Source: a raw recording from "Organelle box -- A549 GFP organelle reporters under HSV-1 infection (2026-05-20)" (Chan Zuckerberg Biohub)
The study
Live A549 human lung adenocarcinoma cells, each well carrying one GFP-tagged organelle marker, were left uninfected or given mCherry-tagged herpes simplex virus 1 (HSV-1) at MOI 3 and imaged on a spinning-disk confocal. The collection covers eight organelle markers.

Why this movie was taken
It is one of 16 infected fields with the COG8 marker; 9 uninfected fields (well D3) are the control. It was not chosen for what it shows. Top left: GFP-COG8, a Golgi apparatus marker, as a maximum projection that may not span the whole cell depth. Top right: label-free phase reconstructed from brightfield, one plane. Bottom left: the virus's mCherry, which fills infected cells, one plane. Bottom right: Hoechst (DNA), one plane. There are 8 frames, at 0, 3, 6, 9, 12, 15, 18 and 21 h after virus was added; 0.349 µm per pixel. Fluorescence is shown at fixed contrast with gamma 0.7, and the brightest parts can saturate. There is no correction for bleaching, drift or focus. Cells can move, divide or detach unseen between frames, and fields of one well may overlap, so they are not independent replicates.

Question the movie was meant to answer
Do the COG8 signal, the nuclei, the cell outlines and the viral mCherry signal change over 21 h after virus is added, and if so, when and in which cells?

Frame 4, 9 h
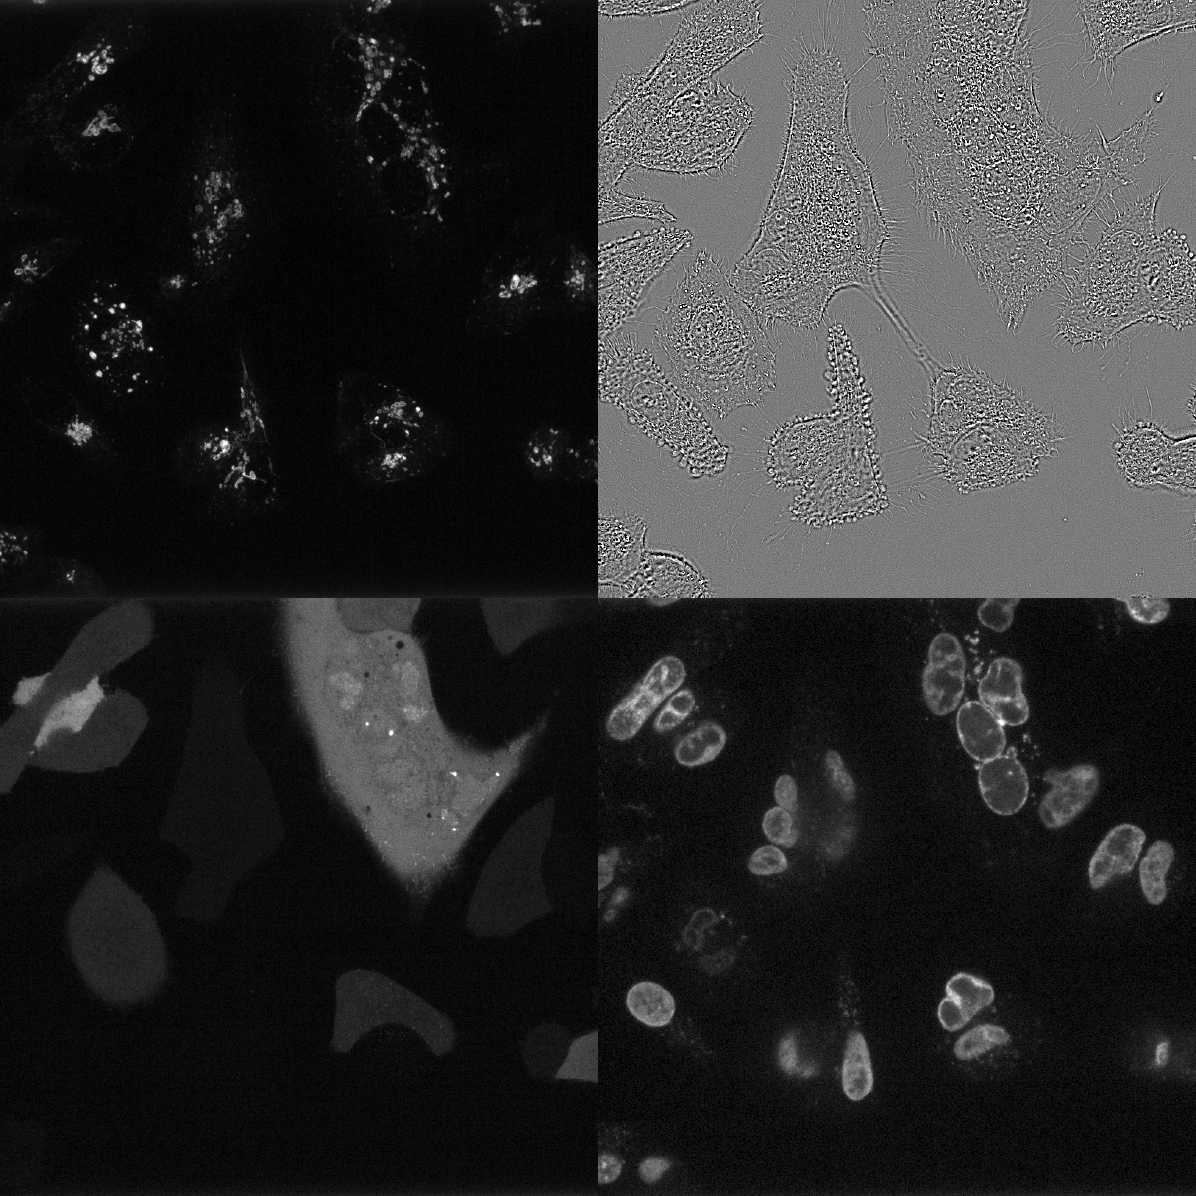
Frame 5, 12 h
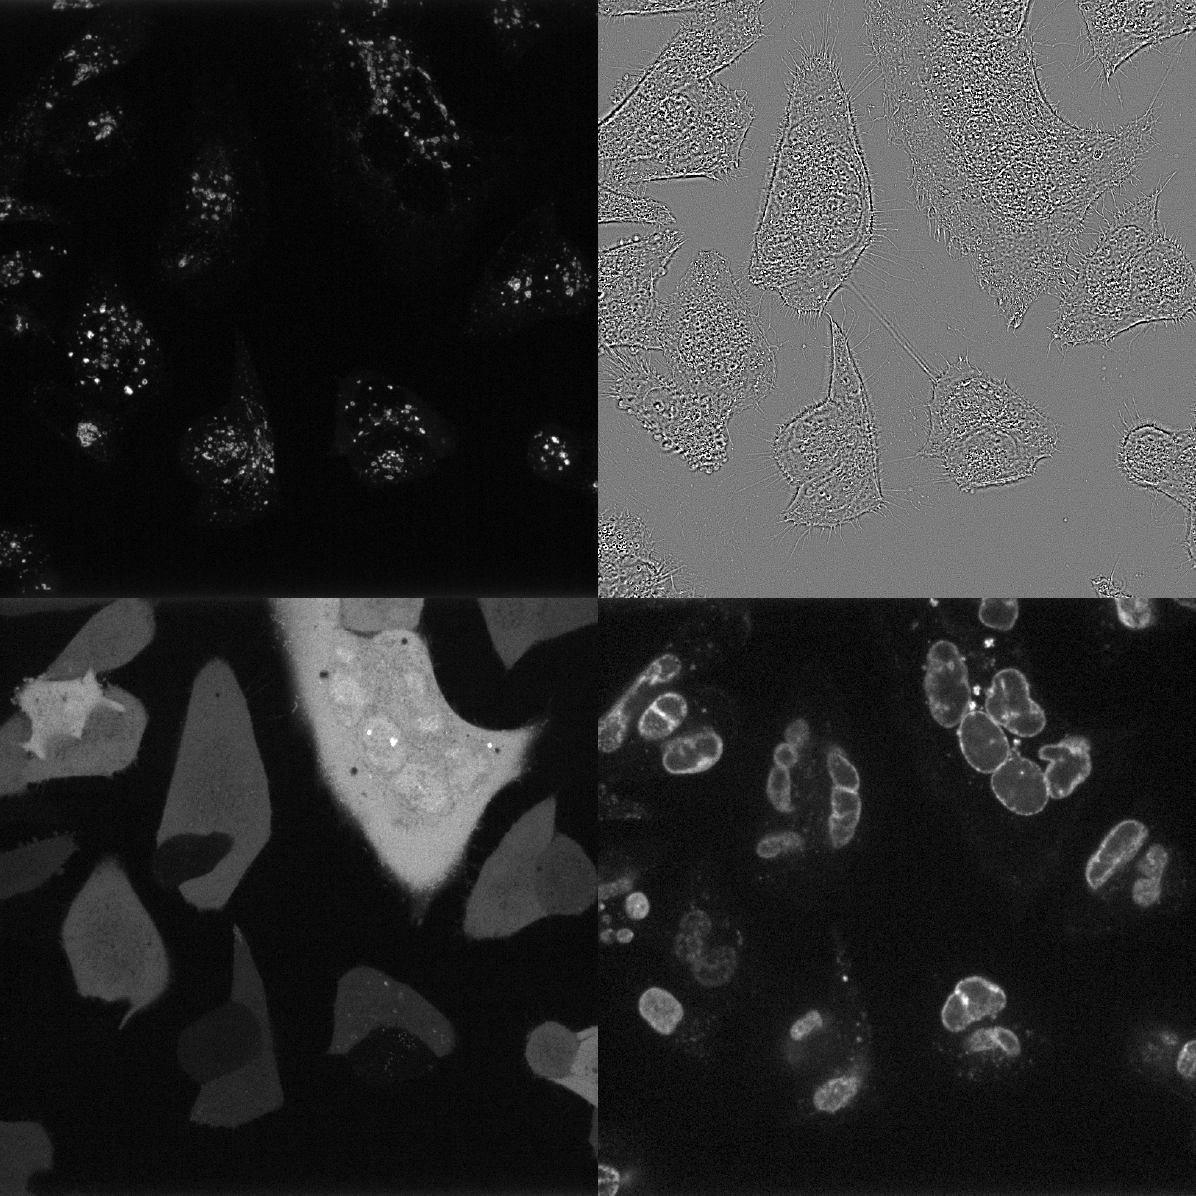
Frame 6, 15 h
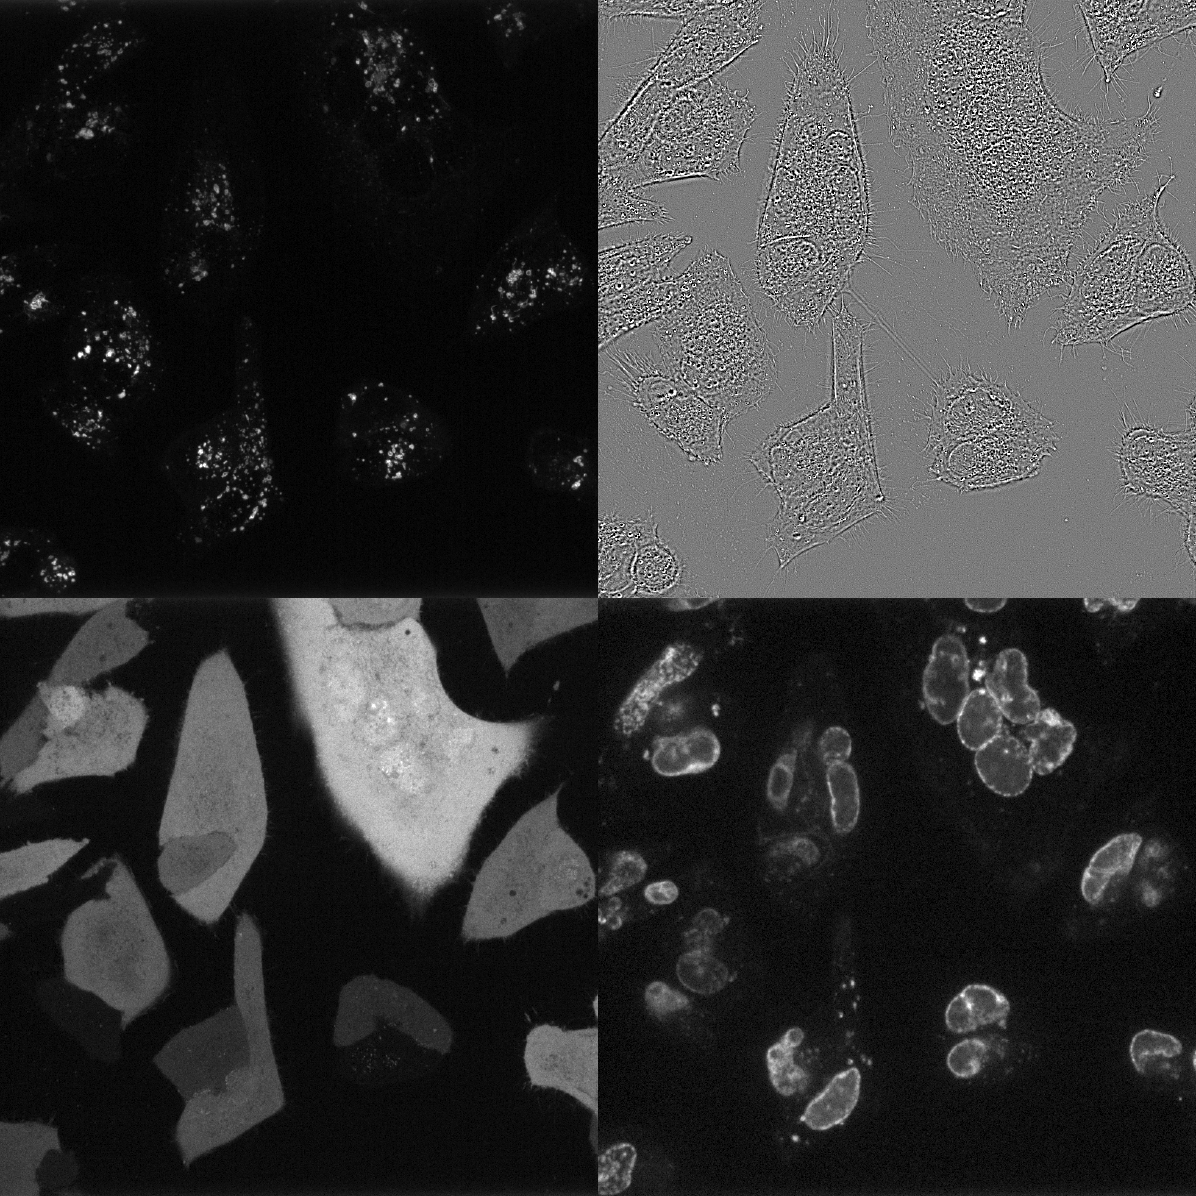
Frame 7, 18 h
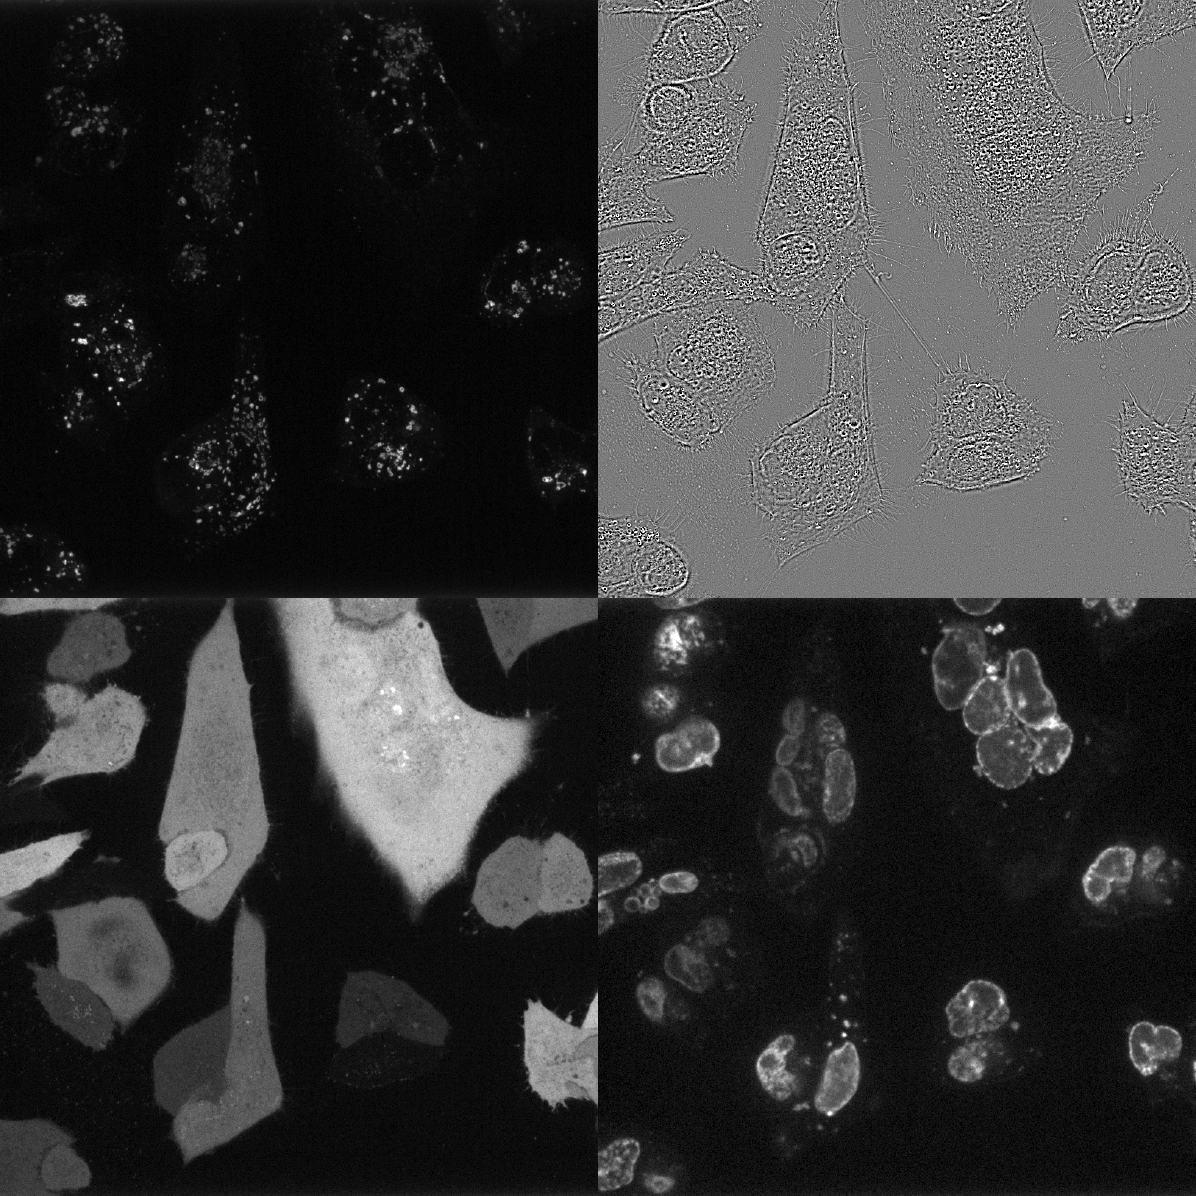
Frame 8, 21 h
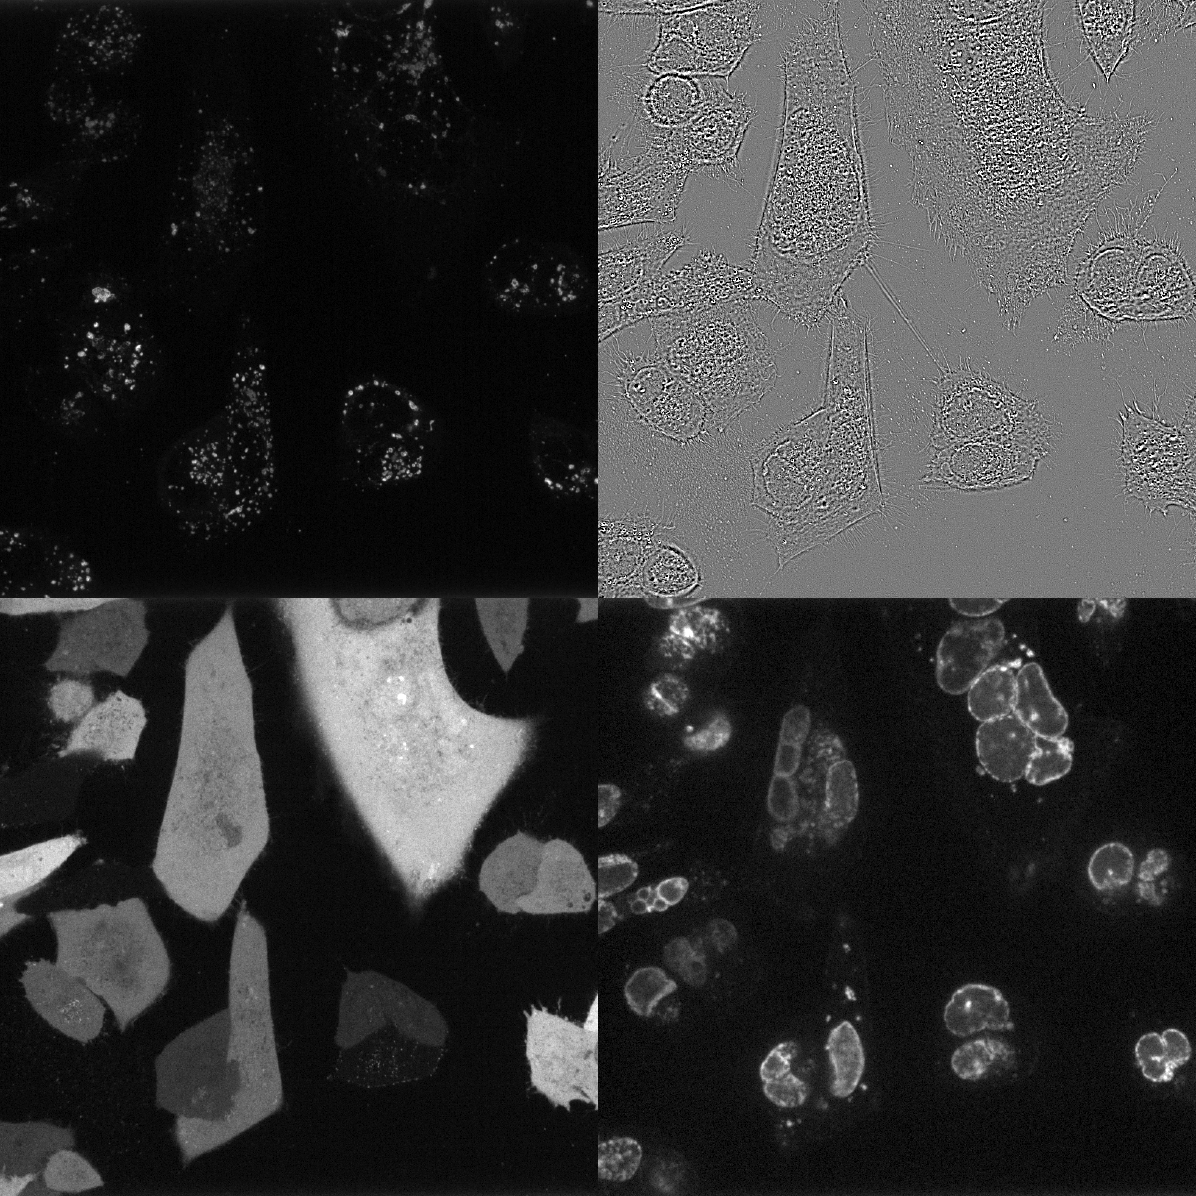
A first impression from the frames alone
A small cell sits inside the tall cell's outline, passes from dimmer to brighter than its host, then vanishes: fusion, or a cell inside a cell?. Seen: at 12 h the small cell is a sharp dark oval in the tall cell's mCherry. It is closer to host level at 15 h, brighter than the host at 18 h, and gone at 21 h, leaving a small irregular dark patch. Its separate mCherry level shows its membrane stayed intact for at least 6 h of contact. Because it replaces the host's signal in a single plane, it may be pushed into or enclosed by the host rather than lying beside it. Inference: the tall cell may have engulfed it (entosis-like) and then broken it down or fused with it. Delayed viral fusion and simple detachment remain possible.

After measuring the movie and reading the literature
A small infected cell probably fuses with its neighbour
In one herpes-infected field, one small cell pressed into a notch of a larger multinucleate cell stays separate for at least six hours, becomes brighter in viral red protein than the larger cell, and is no longer separate three hours later, most likely because the two cells fused, although no frame shows the fusion itself.

Limits first. This is one event in one cell pair, three-hour frames miss the moment, and mCherry and Hoechst are single planes. Neither conserved content nor nuclear number can be tested.

Seen. From 12 to 18 h a small cell with its own nucleus, COG8 spots and granular cytoplasm sits in a notch at the base of a multinucleate cell. Its mCherry is a fifth of the host's at 12 h, two thirds at 15 h and about 30% above it at 18 h. The sharp boundary shows that the cytoplasms did not mix freely for at least 6 h. At 21 h the boundary, COG8 cluster and separate granular territory are gone.

Is it inside? Not in the plane imaged. About 30% of its edge faces medium at 3 of 3 frames. Engulfment is not needed to explain the picture.

Inferred: fusion, about 70%. The notch fills exactly, the granular territories become one, and a small extra nuclear profile joins the host's row. The host is itself multinucleate, and HSV-1 fusion of infected cells is established.

Against, or neutral. All 4 other touching pairs measured stayed separate from 18 to 21 h, so fusion in this interval was 1 of 5 at most. Summed mCherry (+11%) suits mixing, but neighbours ranged from -12% to +69%, so host growth alone is not excluded. Host area would have had to grow 26% without fusion, which spreading could give. COG8 in the tall cell fell 28%, as it did in another pair (32%). A 78 µm2 dark patch is unexplained. Detachment therefore keeps about 17%.

Could the imaging have made it? The boundary loss is not general: other boundaries persist, drift is at most 1.7 px and nothing is saturated. The crossover could partly come from a rounder cell filling the single optical section better, and from the unknown black point; its cause is untested. The GFP projection may not span the whole cell, so a vertical move is unlikely but not excluded.

Repeats. The full sequence was found in 0 of 3 other infected fields, all from the same well. C_3_5 shows a related inset cell, surrounded in plane at 12 h. By medians it never overtakes its host, its right side is open or nearly so later, and part of its outline survives at 21 h. My earlier stronger reading of it is withdrawn. The control has no mCherry and cannot be scored.

Conclusion. The observation is real. The disappearance is most probably ordinary late fusion, with detachment the main rival. The record says nothing about it. Little is new.

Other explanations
1. Detachment or crawling out, with the host spreading into the gap, about 17%. For: rounding at 18 h; mCherry does not discriminate; host area growth fits. Against: exact filling of the footprint, merged granular territory, extra nuclear profile. No matching new bright object at 21 h: of 4 flagged, 2 are existing cells brightening or moving and 2 are at the frame edge. A floating cell would be missed.
2. Engulfment then breakdown, about 8%. For: contraction, dark rim, the unexplained dark patch. Against: about 30% free edge at 3 of 3 frames; no clear vacuole or condensed remnant. In PMC5624876 entosis runs through stages of about 1, 7, 3, 3 and >24 h and leaves visible debris.
3. Moved out of the mCherry plane, about 4%. Against: its COG8 cluster is also gone from the projection, and phase shows no outline. The projection may not span the whole cell, so not zero.
4. Display or splice artefact, about 1%.

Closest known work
Nearest: PMC8472851 (opened in passages), a review stating that HSV-1 gB, gD and gH/gL are the core machinery for fusion of infected cells and that some mutants form syncytia. Same: the inferred process. Left as new: only a single-cell time course of unequal reporter levels, n = 1.
PMC12499918 (opened in passages): HSV-1 evolving to syncytial plaques in Vero cells. Same: HSV-1 syncytia. Differs: plaque and genetic scale.
PMC5624876 (opened in passages): entosis in adherent A431 and MCF7 cells. Same: one cell in another beside a crescent host nucleus, as C_3_5 resembles. Differs: uninfected; inner cells are degraded or exit.
PMC5676043 (not opened; search result): single-cell variability in HSV-1 infection. Same: cells differ in viral expression. Differs: the abstract does not mention fusion.

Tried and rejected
Summed and mean mCherry as proof of fusion: does not discriminate. COG8 and Hoechst totals: uninformative. My first reading that the C_3_5 inner cell overtakes its host: withdrawn; its mean was raised by bright spots and the median stays below. My reading that it stays fully ringed: withdrawn after 12 h. Merging of other C_3_5 cells as a positive control for fusion: withdrawn; lobes of different brightness remain at 21 h and overlap could explain it. Detached cell at 21 h: none matched. Entosis in HSV-1: no paper found.

